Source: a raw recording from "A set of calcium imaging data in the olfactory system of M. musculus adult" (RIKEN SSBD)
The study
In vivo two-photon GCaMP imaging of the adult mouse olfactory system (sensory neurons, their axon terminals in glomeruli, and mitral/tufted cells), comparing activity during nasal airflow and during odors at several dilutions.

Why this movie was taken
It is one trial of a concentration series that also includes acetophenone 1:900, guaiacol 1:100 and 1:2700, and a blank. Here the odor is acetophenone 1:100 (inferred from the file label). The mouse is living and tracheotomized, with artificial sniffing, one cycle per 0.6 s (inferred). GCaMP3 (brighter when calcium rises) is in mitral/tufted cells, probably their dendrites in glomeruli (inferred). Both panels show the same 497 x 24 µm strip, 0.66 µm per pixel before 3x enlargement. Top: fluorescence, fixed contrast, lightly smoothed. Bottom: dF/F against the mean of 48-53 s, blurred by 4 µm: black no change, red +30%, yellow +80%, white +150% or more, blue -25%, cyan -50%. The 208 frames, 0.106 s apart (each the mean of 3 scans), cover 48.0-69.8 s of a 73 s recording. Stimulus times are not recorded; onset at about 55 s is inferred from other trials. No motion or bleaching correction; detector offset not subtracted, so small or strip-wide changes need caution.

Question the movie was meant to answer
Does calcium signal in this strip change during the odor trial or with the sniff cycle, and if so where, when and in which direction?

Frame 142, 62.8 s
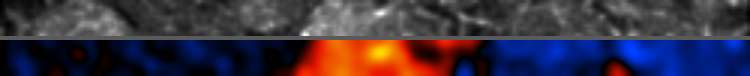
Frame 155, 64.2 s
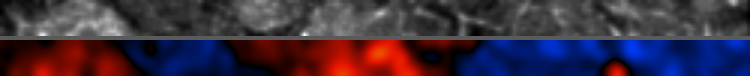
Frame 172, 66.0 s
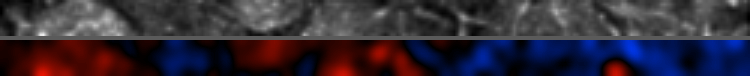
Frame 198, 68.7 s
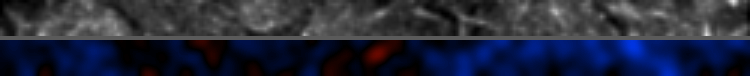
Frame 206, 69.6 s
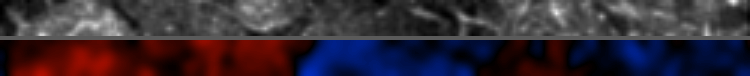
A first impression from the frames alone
The middle glomerulus stays out of step with its neighbours after its odor response has gone. Before odor the middle glomerulus and the bright tuft peak within about 0.05 s of each other. From about 62.8 s they run nearly opposite. The opposition remains at 69.6 s, when the raised core is gone: the middle is 6-10% below its mean while the neighbours crest near 13%, with a sharp border between them. By 69.8 s its low becomes shallower as the neighbours fall. This could be a several-second memory of the odor in one channel, through adapted receptors that answer airflow late or weakly, presynaptic inhibition, or release depression. The last part covers only one or two cycles, so its phase is poorly fixed.

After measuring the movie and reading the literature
After strong odor, one glomerulus pulses backwards
In one recording of one mouse, for about seven seconds after a strong dose of acetophenone ended, one patch of the olfactory bulb dimmed at the moment in each artificial sniff when its neighbours brightened, although before the odor they had all brightened almost together.

What cannot be settled comes first. There is one trial of acetophenone 1:100, with no odor or airflow trace and no sensory-terminal imaging, so repeatability and cause are untested. One test of my preferred cause failed: the reversed rhythm shrinks with the fading mean, but only because both fall with time. After removing the time trend the correlation is 0.24 for the middle glomerulus and -0.02 for its neighbour.

What is seen is clear. Before odor the middle glomerulus leads the bright tuft by 31±2°. During acetophenone its peak moves earlier, to -103° relative to the tuft's pre-odor phase. At offset, near 62 s, it jumps to -175° and stays there. In single sniff cycles the middle runs opposite to the tuft in 12 of 12 cycles after odor and 0 of 11 before; its darker neighbour does so in 11 of 12, while the small round territory and the right glomerulus do so in none. The reversal fills one territory with sharp borders. The neighbour's rhythm is weak and scattered after 67.5 s.

It is not an imaging fault. Movement is under a tenth of a micrometre, frames are not repeated and saturation is negligible. Three-scan averaging affects all regions alike, and even and odd frames give 176° and 175°. The excerpt ends before any recovery.

The reversal is in 1 of 5 movies. The blank and both guaiacol trials show 0 of 12 cycles. Acetophenone 1:900 leaves a 3-4% rhythm with 1 of 12 cycles beyond 120°, which is unreliable at that size. In guaiacol 1:100 the right glomerulus keeps a smaller advance of 53-78°.

The first reader's observation therefore holds. 'After its odor response has gone' does not: the region rests at -37% after 1:900, so some response probably remains. A several-second, one-channel memory fits; depression alone does not.

I favour, at about 40%, a fading odor response interrupted by each clean sniff. A raised mean alone is not enough, since other raised regions do not invert. Sniff-locked inhibition is close behind: the jump coincides with recovery of the tuft's rhythm, but amplitudes do not follow the tuft consistently. A continuing odor-evoked phase advance is third.

The nearest paper opened, PMC6597857, reports incomplete clearance and suppression seen only at high ongoing activity. A whole territory reversing after odor is what remains new. The likely source, Iwata et al. 2017, could not be read.

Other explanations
1) Sniff-locked lateral or presynaptic inhibition of a persistently active glomerulus (about 30%). For: the jump from -103° to -175° at 60.8-62.0 s coincides with recovery of the tuft's rhythm (5 to 14%), and the dip coincides with the tuft peak. Against: cycle amplitude does not follow tuft amplitude consistently (detrended r 0.65 for the middle in single cycles but -0.60 in two-cycle windows; -0.41 and -0.87 for the adjoining territory); no inversion in the blank, though the middle is not raised there. Blocking inhibition was not tested.
2) Odor-evoked phase advance carried on (about 20%). For: continuous direction through odor and offset; the right glomerulus in guaiacol 1:100 keeps an advance of 53-78°, and the right glomerulus also moves to about +110 to +135° during acetophenone, so large odor-time shifts are ordinary here. Against: an extra 50-70° within about 1.2 s at offset, then fixed phase for 7 s while the response fades.
3) Receptor adaptation or release depression alone (about 5%): predicts a weak rhythm, as after 1:900, not a strong reversed one.
4) Motion, averaging, saturation, display or slow-decay artefact (under 3%): excluded as far as testable.
5) Changed airflow at offset: not sufficient alone, since tuft, small, right and far regions shift only -2 to +11° in the same period. The blank does show a stimulus-time change at 55.5-61.5 s (tuft about -25%, far up to +18%), so odor-line switching matters then.

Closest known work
NEAREST OPENED: PMC6597857 (passages read). Same: artificial inhalation, two-photon imaging of mitral/tufted cells, suppression by inhaled clean air, suppression visible only with high ongoing activity, small post-odor transients from incomplete clearance. Differs: 0.25 Hz inhalation, single cells. Left as new: one glomerular territory moving from in step to opposite after one strong odor, with fixed phase for 12 cycles; no such report in the passages read.
PMC8059884 (passages read): slow returns to baseline after offset, and suppression already in glutamate input with little evidence for lateral inhibition, which weakens rival 1; no phase reversal in passages read.
Iwata et al. 2017 Neuron (not opened): likely source; odor-dependent phase by its title.
Patterson et al. 2013 'odor afterimage' (not opened): remembered lead only.
PMC7485133 (passages): persistent mitral discharge after odor. PMC3578271 (passages): OFF responses in juxtaglomerular neurons. PMC3610170 (passages): offset responses follow sniff bursts. PMC4672005, PMC3027679, PMC3432043, PMC8127944, PMC10904487 (passages): nothing on post-odor inversion found.

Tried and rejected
Amplitude-mean correlation as evidence for a fading response: withdrawn, since it vanishes after removing time (middle 0.24 and 0.15, adjoining -0.02 and 0.23 for one- and two-cycle windows). Amplitude following tuft amplitude as evidence for lateral inhibition: inconsistent sign. Raised mean alone as the cause: not supported by the right glomerulus after guaiacol 1:100 or the tuft after 1:900. Slow decay mimicking a phase shift: rejected by cubic detrending and single-cycle fits. Positive sum of airflow and odor-phase rhythms: rejected. Motion, repeated frames, saturation, frame averaging: rejected. Depression alone: disfavoured by the size of the reversed rhythm.

